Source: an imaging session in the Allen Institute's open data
# Still stripes, moving activity: the visual cortex of a running mouse

For an hour, a head-fixed mouse ran on a disc in front of motionless black and white stripes. When the stripes were horizontal, one group of neurons in its primary visual cortex switched on and stayed on until the picture changed. When they were vertical, the activity would not stay put. About 13 times a minute, with nothing happening on the screen, it shifted from one group of neurons to another. These groups formed a closed ring. Jumps one way round it tended to come as the mouse braked, and jumps the other way as it sped up.

The likeliest explanation is that the eyes were flicking sideways, and that these neurons report where each stripe edge lies on the retina. No eye record is available, so that part is inference. The session also shows a slower handover: a new picture first excites cells that fade within a second or two, and then cells, commoner at depth, whose activity builds for several seconds.

## The circuit and the experiment

Primary visual cortex (V1) receives the eye's signals through the thalamus, mainly in layer 4, and passes them up to layers 2 and 3. Many of its neurons prefer edges of one orientation. Classically, "simple" cells also care about phase, meaning exactly where the light and dark bars fall, while "complex" cells respond wherever the bars are.

The mouse was a 12-week-old female whose excitatory and inhibitory neurons alike made the calcium indicator jGCaMP8s, tethered in the cell body. A two-photon microscope sampled eight planes, each 400 µm square, about 9.5 times a second. They ran from 39 to 316 µm deep, from layer 1 to roughly the top of layer 4. The account below covers about 2,700 cells, with likely duplicates counted once. Responses are percentage rises in fluorescence above baseline.

This was an early stage of training in a task where licking after a change of picture earns water (Groblewski and colleagues, 2020). A full-screen grating stayed on for 7 to 29 seconds, typically 8, and was then replaced by one at right angles, with no blank between. There were 383 changes among four gratings. The pictures themselves are not available. Following the standard protocol, I take them to be vertical and horizontal stripes, each in two versions, A and B, with black and white swapped.

Judging by the lick sensor, the mouse did not perform the task. One lick was registered all hour, and no reward was earned. It received 39 free drops, on the first five changes and every eleventh thereafter. It was moving 93% of the time and covered about 660 metres. This is therefore the cortex of an active animal looking at pictures that it was not yet using to get water.

## What the cells did

### 1. Neurons hold a still picture, and its negative recruits different neurons

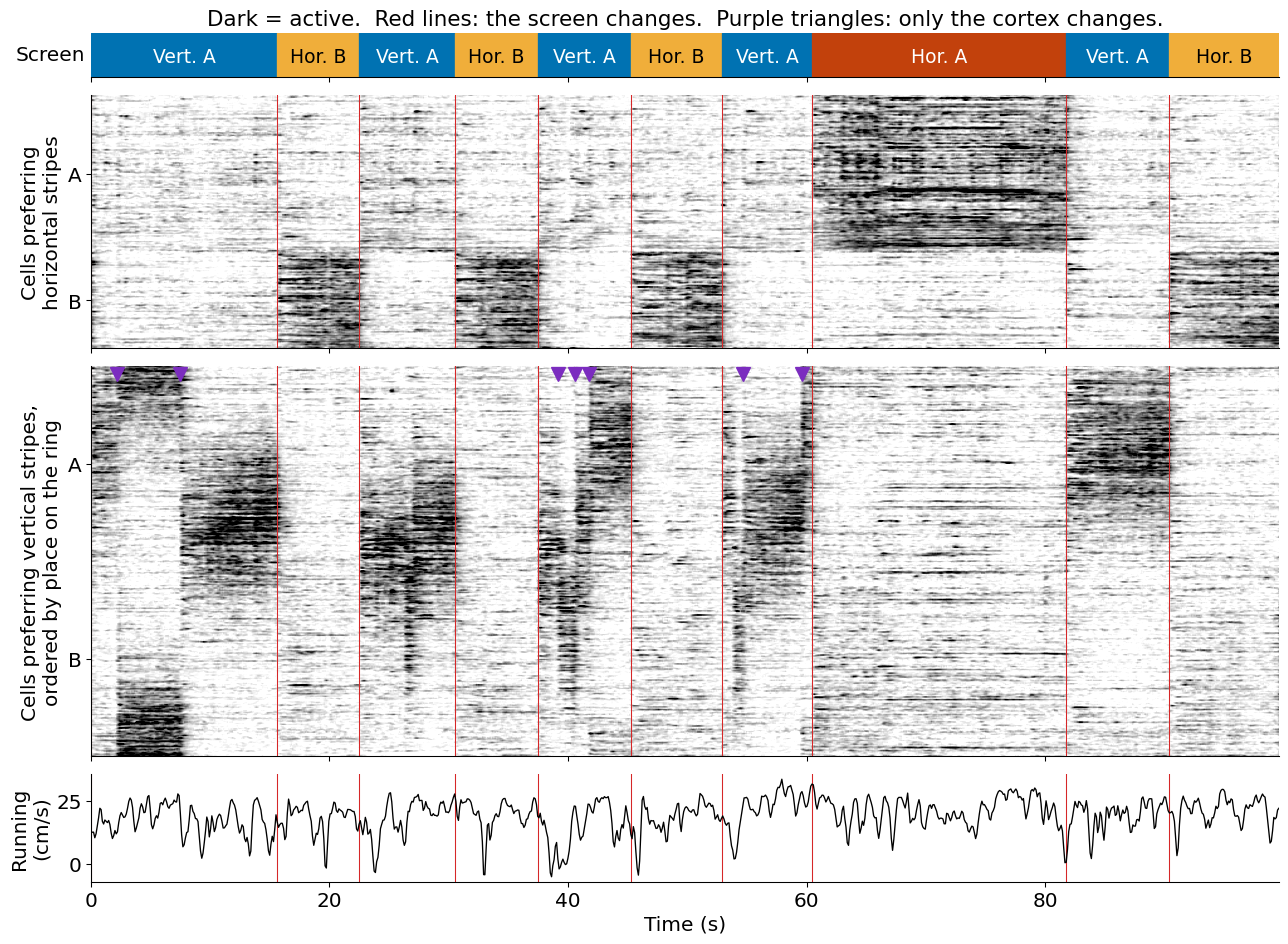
The figure shows 100 seconds of the session, with one row per cell and cells grouped by preference. Purple triangles mark jumps in activity with the screen unchanged. Screen changes set off a population burst that peaked within 0.2 seconds, as precisely late in the hour as early. Forty sham changes, in which the picture stayed the same, set off nothing.

Activity then persisted. Between 3 and 6.5 seconds after a change, 40% of all cells were strongly selective, meaning that the identity of the grating explained over a quarter of their variation between presentations. With the gratings shuffled, no cell reached a tenth. Around six seconds in, the population still identified the grating on 96% of held-out presentations.

The clearest cases were 447 cells that preferred a horizontal grating. On presentations not used to pick them, they sat 43% above baseline for their own grating and 6% above for vertical stripes. For the other horizontal grating they sat only 4% above. Across the whole population, the patterns for the two horizontal gratings were uncorrelated, although both had the same orientation.

These cells did not tire. On the 12 horizontal presentations that lasted over 15 seconds, the held signal was 40% at about 5 seconds and 44% at about 14.

This is how simple cells should behave. A receptive field with separate light-preferring and dark-preferring zones is excited by one placement of the bars and gets the wrong input from its negative. Small eye movements may help to keep the input fresh, so a still screen need not mean a perfectly still retinal image.

### 2. Vertical stripes put the population on a ring

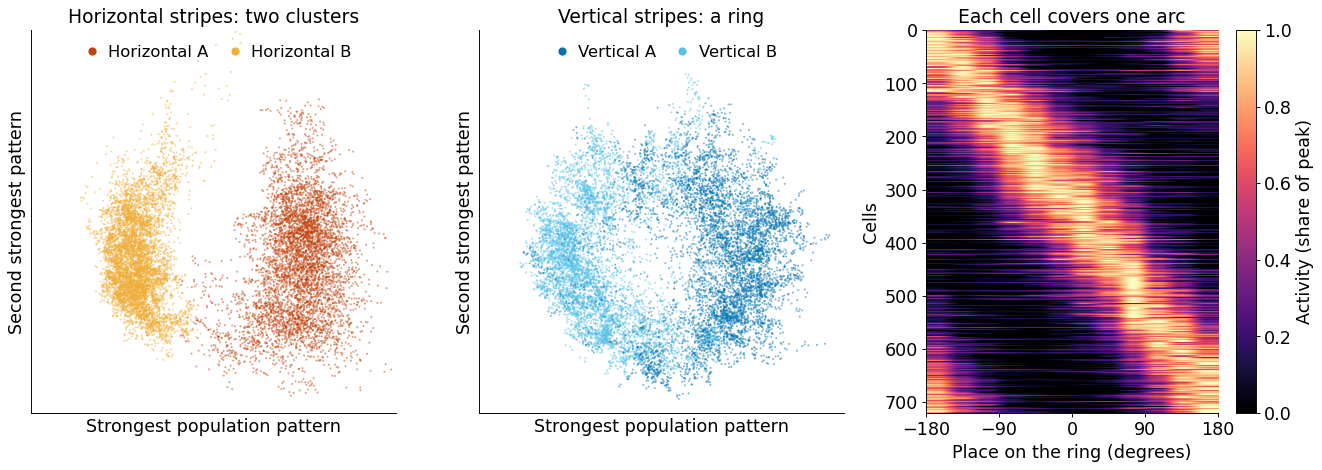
Each dot in the left and middle panels is the state of the whole population at one moment of running, at least two seconds after a change. The horizontal gratings produced two separate clusters. The vertical gratings produced a hollow ring. Versions A and B favoured opposite sides, but either could put the population almost anywhere on it.

The cells belonging to the wrong version were the more active group for 16% of vertical viewing time, against 0.5% of horizontal viewing time. Every error in identifying the grating was a confusion between the two vertical ones.

The right panel shows 720 cells that were strongly driven by vertical stripes. Each was active over about a third of the ring, and together they covered all of it. On the side opposite its peak, the typical cell kept almost none of its held response. Only 4% of cells kept more than half, as a complex cell would. Such tolerance was somewhat commoner in the onset burst, at 8% of cells driven by vertical stripes and 15% of those driven by horizontal ones. Neighbours in the tissue had essentially unrelated places on the ring.

Position on the ring was shared across depth. Cells at 39–157 µm and cells at 276–316 µm, taken separately, agreed on it to a median of 8 degrees out of 360, against 60 degrees when their records were shifted in time. Among the 720 cells, knowing which vertical grating was on the screen typically explained about 6% of moment-to-moment variation. Adding the ring position, read from cells in other planes, raised that to 31%.

A ring is what a bank of simple cells should produce if stripes slide across the retina, because a shift of one full stripe cycle restores the original image. Much of what looks like unreliability in these neurons is therefore one shared variable, most probably the phase of the stripes on the retina.

### 3. Jumps round the ring are tied to braking and speeding up

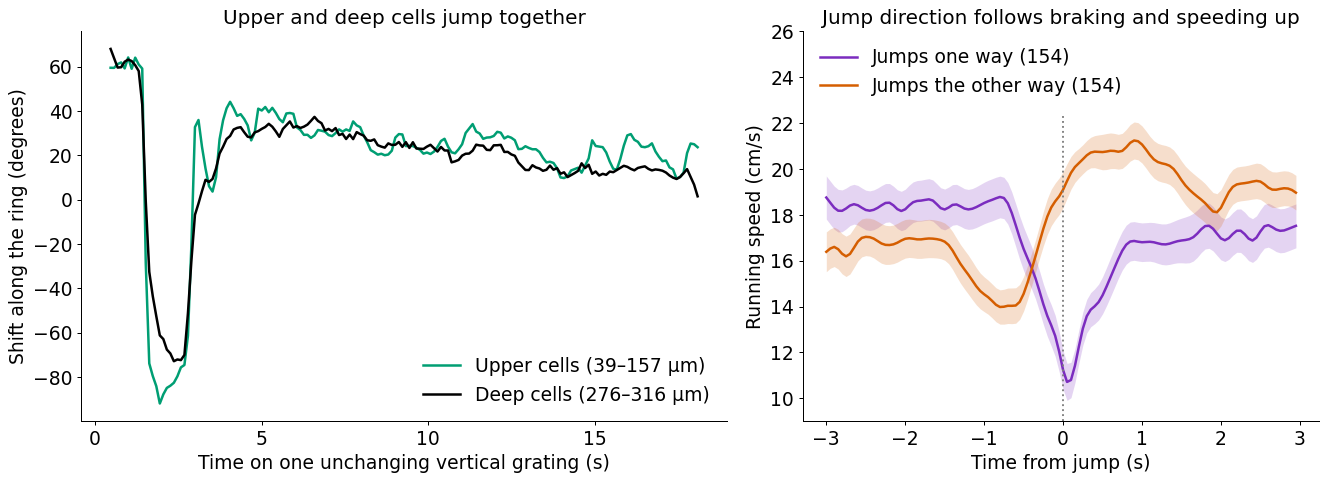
The population mostly rested at one place on the ring and then moved within a few tenths of a second. It made 308 jumps of at least 45 degrees in 23 minutes of steady vertical viewing. The median jump was 87 degrees, a quarter of a cycle. Small or quickly reversed jumps escape this count. Jumps came with a population burst averaging about 60% of that caused by a real screen change.

Half the jumps went each way. Those in one direction came as the mouse slowed, by 5.8 cm/s on average, and the slowing began about 0.6 seconds before the cortex jumped. Those in the other direction came as it sped up, by 5.7 cm/s, on average out of a brief dip. The rule held for 76% of jumps and for both vertical gratings, and none of 500 time-shifted comparisons came close. In 74 seconds of standing still there were only a handful of jumps.

Other work suggests a mechanism. Head-fixed mice make rapid eye movements averaging about 7 degrees of visual angle, and 97% of them are roughly horizontal (King and colleagues, 2023). Spontaneous ones tend to follow an attempted head turn (Zahler and colleagues, 2021). A sideways glance carries vertical stripes across a receptive field, but slides horizontal stripes along their own length and changes little.

The duller explanations fit poorly. Brain movement or a surge of arousal should disturb both orientations, and smaller fluctuations were indeed common under both. Yet the population pattern was largely replaced within a second 165 times under vertical stripes and fewer than 10 times under horizontal ones, in nearly equal viewing time. The ring was also the same with and without correction for the glow of surrounding tissue.

Two results are less tidy. Only 33% of hard brakes under vertical stripes came with a jump, against 19% by chance, so braking does not force one. And a displacement on the ring did not reliably carry over to the next vertical grating, as a long-held gaze would, although frequent glances could have erased it. Switching generated within the brain is not strictly excluded.

### 4. Fading cells hand over to building cells, which are commoner at depth

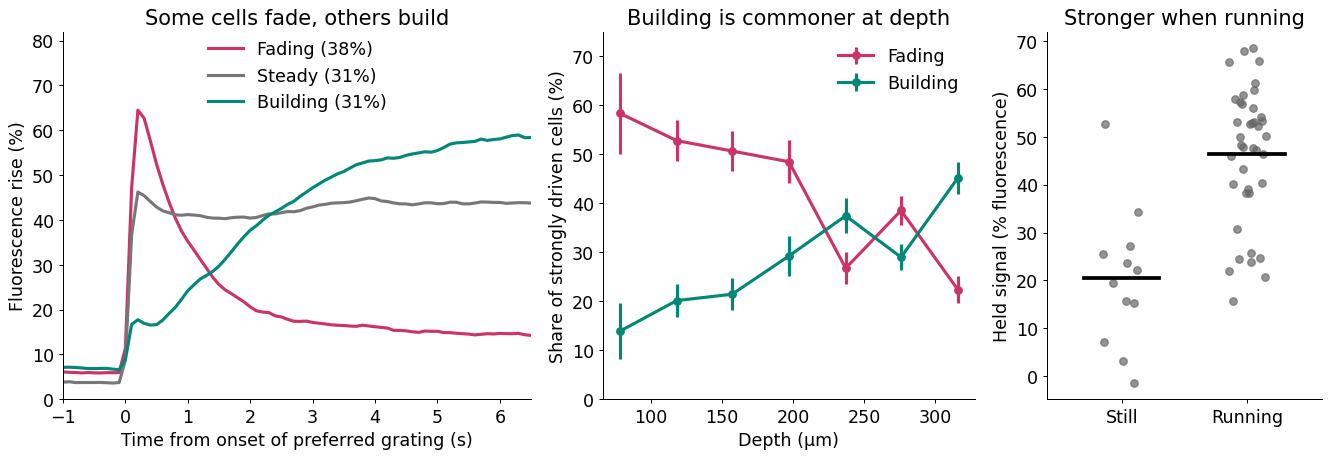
About two cells in five rose by more than 20% from their level before the change. Of these, 38% were fading cells, with a late response less than half their early one. Another 31% were building cells, with the reverse relation, and the rest were steady. These are divisions of a continuum, so the shares depend on where it is cut. But they were reliable: 89% of cells kept their label on held-out presentations, and almost none swapped between fading and building.

Fading cells peaked at 64% within 0.2 seconds and were down to 21% by two seconds. Building cells, on average, took 1.7 seconds to get halfway and were at 58% by six seconds.

The mixture changed with depth. Between 78 and 197 µm, 51% of strongly driven cells faded and 23% built. At 316 µm, 22% faded and 45% built. The gradient remained among only the largest responses, and among cells preferring horizontal stripes, which the jumps hardly affect.

A sluggish indicator cannot be the whole cause, because building cells dropped halfway within about 0.3 seconds of their grating ending. Calcium accumulation probably does exaggerate the climb. Between one second and the plateau their fluorescence more than doubled, while a rough estimate of their firing rose by only about a third.

A climb towards the next change could be mistaken for anticipation. The jumps argue against that. Cells newly recruited by a jump climbed from 46% at one second to 62% at four seconds, much like cells recruited by a screen change, which went from 42% to 57%. The climb seems to restart when a cell's input begins, regardless of the task's schedule.

Heintz and colleagues (2022) found both falling and rising responses to drifting gratings in layer 2/3. They traced the difference to the balance of input from parvalbumin and somatostatin interneurons. Slowly easing inhibition is thus a plausible cause here, though no interneurons were identified. My guess is that deeper cells also get steadier drive from the thalamus, leaving upper cells to emphasise what is new.

### 5. When a grating ends, the cells for its negative flare

Cells preferring one horizontal grating gave a brief response when the other horizontal grating disappeared. They rose by 11%, against about 4% when that grating appeared and 27% at the onset of their own. The rise was reliable in 55% of these 447 cells and largely over within a second.

Cells preferring vertical stripes did the same. When a vertical grating ended, those half a ring away from the activity that had just stopped rose from 2% to 17%. Those a quarter of the ring away stayed near 15%, and their estimated firing just after the change was half as great.

This resembles a negative afterimage. Removing a bright bar darkens that patch of retina, which is what a cell preferring a dark bar there responds to. Release from inhibition could add to it. However, every ending here was also the start of another grating, so some of the flare is probably a general response to change.

### 6. The held signal is about twice as large during running

Sustained rest totalled little more than two minutes, nearly all in the first quarter of an hour. The right panel of the last figure compares horizontal presentations from that period. The held signal, here the gap between cells preferring the displayed grating and cells preferring its negative, was 46% during running (40 presentations) and 20% at rest (12). Five of the six presentations containing both states went the same way.

Rest weakened the picture without erasing it, since the correct group still led for 92% of resting time. Running faster than 10–20 cm/s added little. The onset response of the preferring cells was also smaller at rest, 21% against 33%, but the burst averaged over all cells was not, at 6% against 5%.

Running is known to shift V1 neurons from transient towards sustained responses within the first second (Horrocks and colleagues, 2024). This session suggests the benefit extends over many seconds. Arousal could supply it, and so could the extra retinal jitter of a running animal. The two cannot be separated here.

### 7. The mouse noticed the changes, but a reward signal in V1 is doubtful

Although hardly a lick was registered, the mouse reacted. About 0.4 seconds after unrewarded changes it slowed by 1.9 cm/s from an average of 19, which it did not do at random moments. After free drops it slowed to about 4 cm/s, so it noticed those too. It may have been drinking without tripping the lick sensor.

The hesitation at unrewarded changes grew from almost nothing in the first quarter of the session to 4.4 cm/s in the last. That looks like learning, but running speed rose from 9 to 26 cm/s over the same period. Once speed was allowed for, elapsed time had no reliable effect. The cortical burst did not grow either, and its size did not predict the hesitation.

After a drop, 12% of cells differed from their usual response, some upwards and some downwards. Slowing alone did not explain them. But such cells made up 28% of those at the image border and only 10% of those inside, a sign that the tissue moved when the water came. Some may carry real signals about reward or mouth movement, but this session cannot establish it.

### 8. Weakly driven cells are commonest near the surface

In 11% of cells, no grating produced an onset response of even 5%, and held levels differed by less than 5% between gratings. They made up 44% of cells at 39–78 µm and 1% at 276–316 µm. Only one of the 41 cells in the shallowest plane was strongly driven.

Part of this gradient is a matter of scale, because fluorescence swings of every kind were about three times smaller near the surface. Judged against each cell's own variability, 16% of the shallow cells and 3% of the deep ones barely responded. Most weakly driven cells also showed some small effect of the gratings, which could be their own or light from their neighbours.

Most of these cells were not silent. About three quarters showed the sharp upward excursions typical of calcium events. Running raised activity in 39% of them and lowered it in 19%, compared with 51% and 7% of other cells.

The neurons of layer 1 are known to be inhibitory and to receive much long-range and state-related input, which may explain the shallowest cases. Others probably prefer oblique or moving edges that were never shown.

## What this says about V1

In this one mouse, the upper layers of V1 kept a lasting, phase-specific copy of a still picture. Very few strongly driven cells went on signalling "vertical" regardless of where the bars fell. A circuit that learns this task could pool across the ring, or else detect the swap between horizontal and vertical groups.

It could not safely rely on a burst of activity alone. Under vertical stripes, jumps and their smaller bursts came about twice as often as the screen changed, probably because the animal was shifting its gaze. My guess is that part of learning to detect a change is learning to discount these self-made ones. Recording the eye alongside the same cells would test the first step directly: position on the ring should follow horizontal eye position, one turn per stripe cycle.

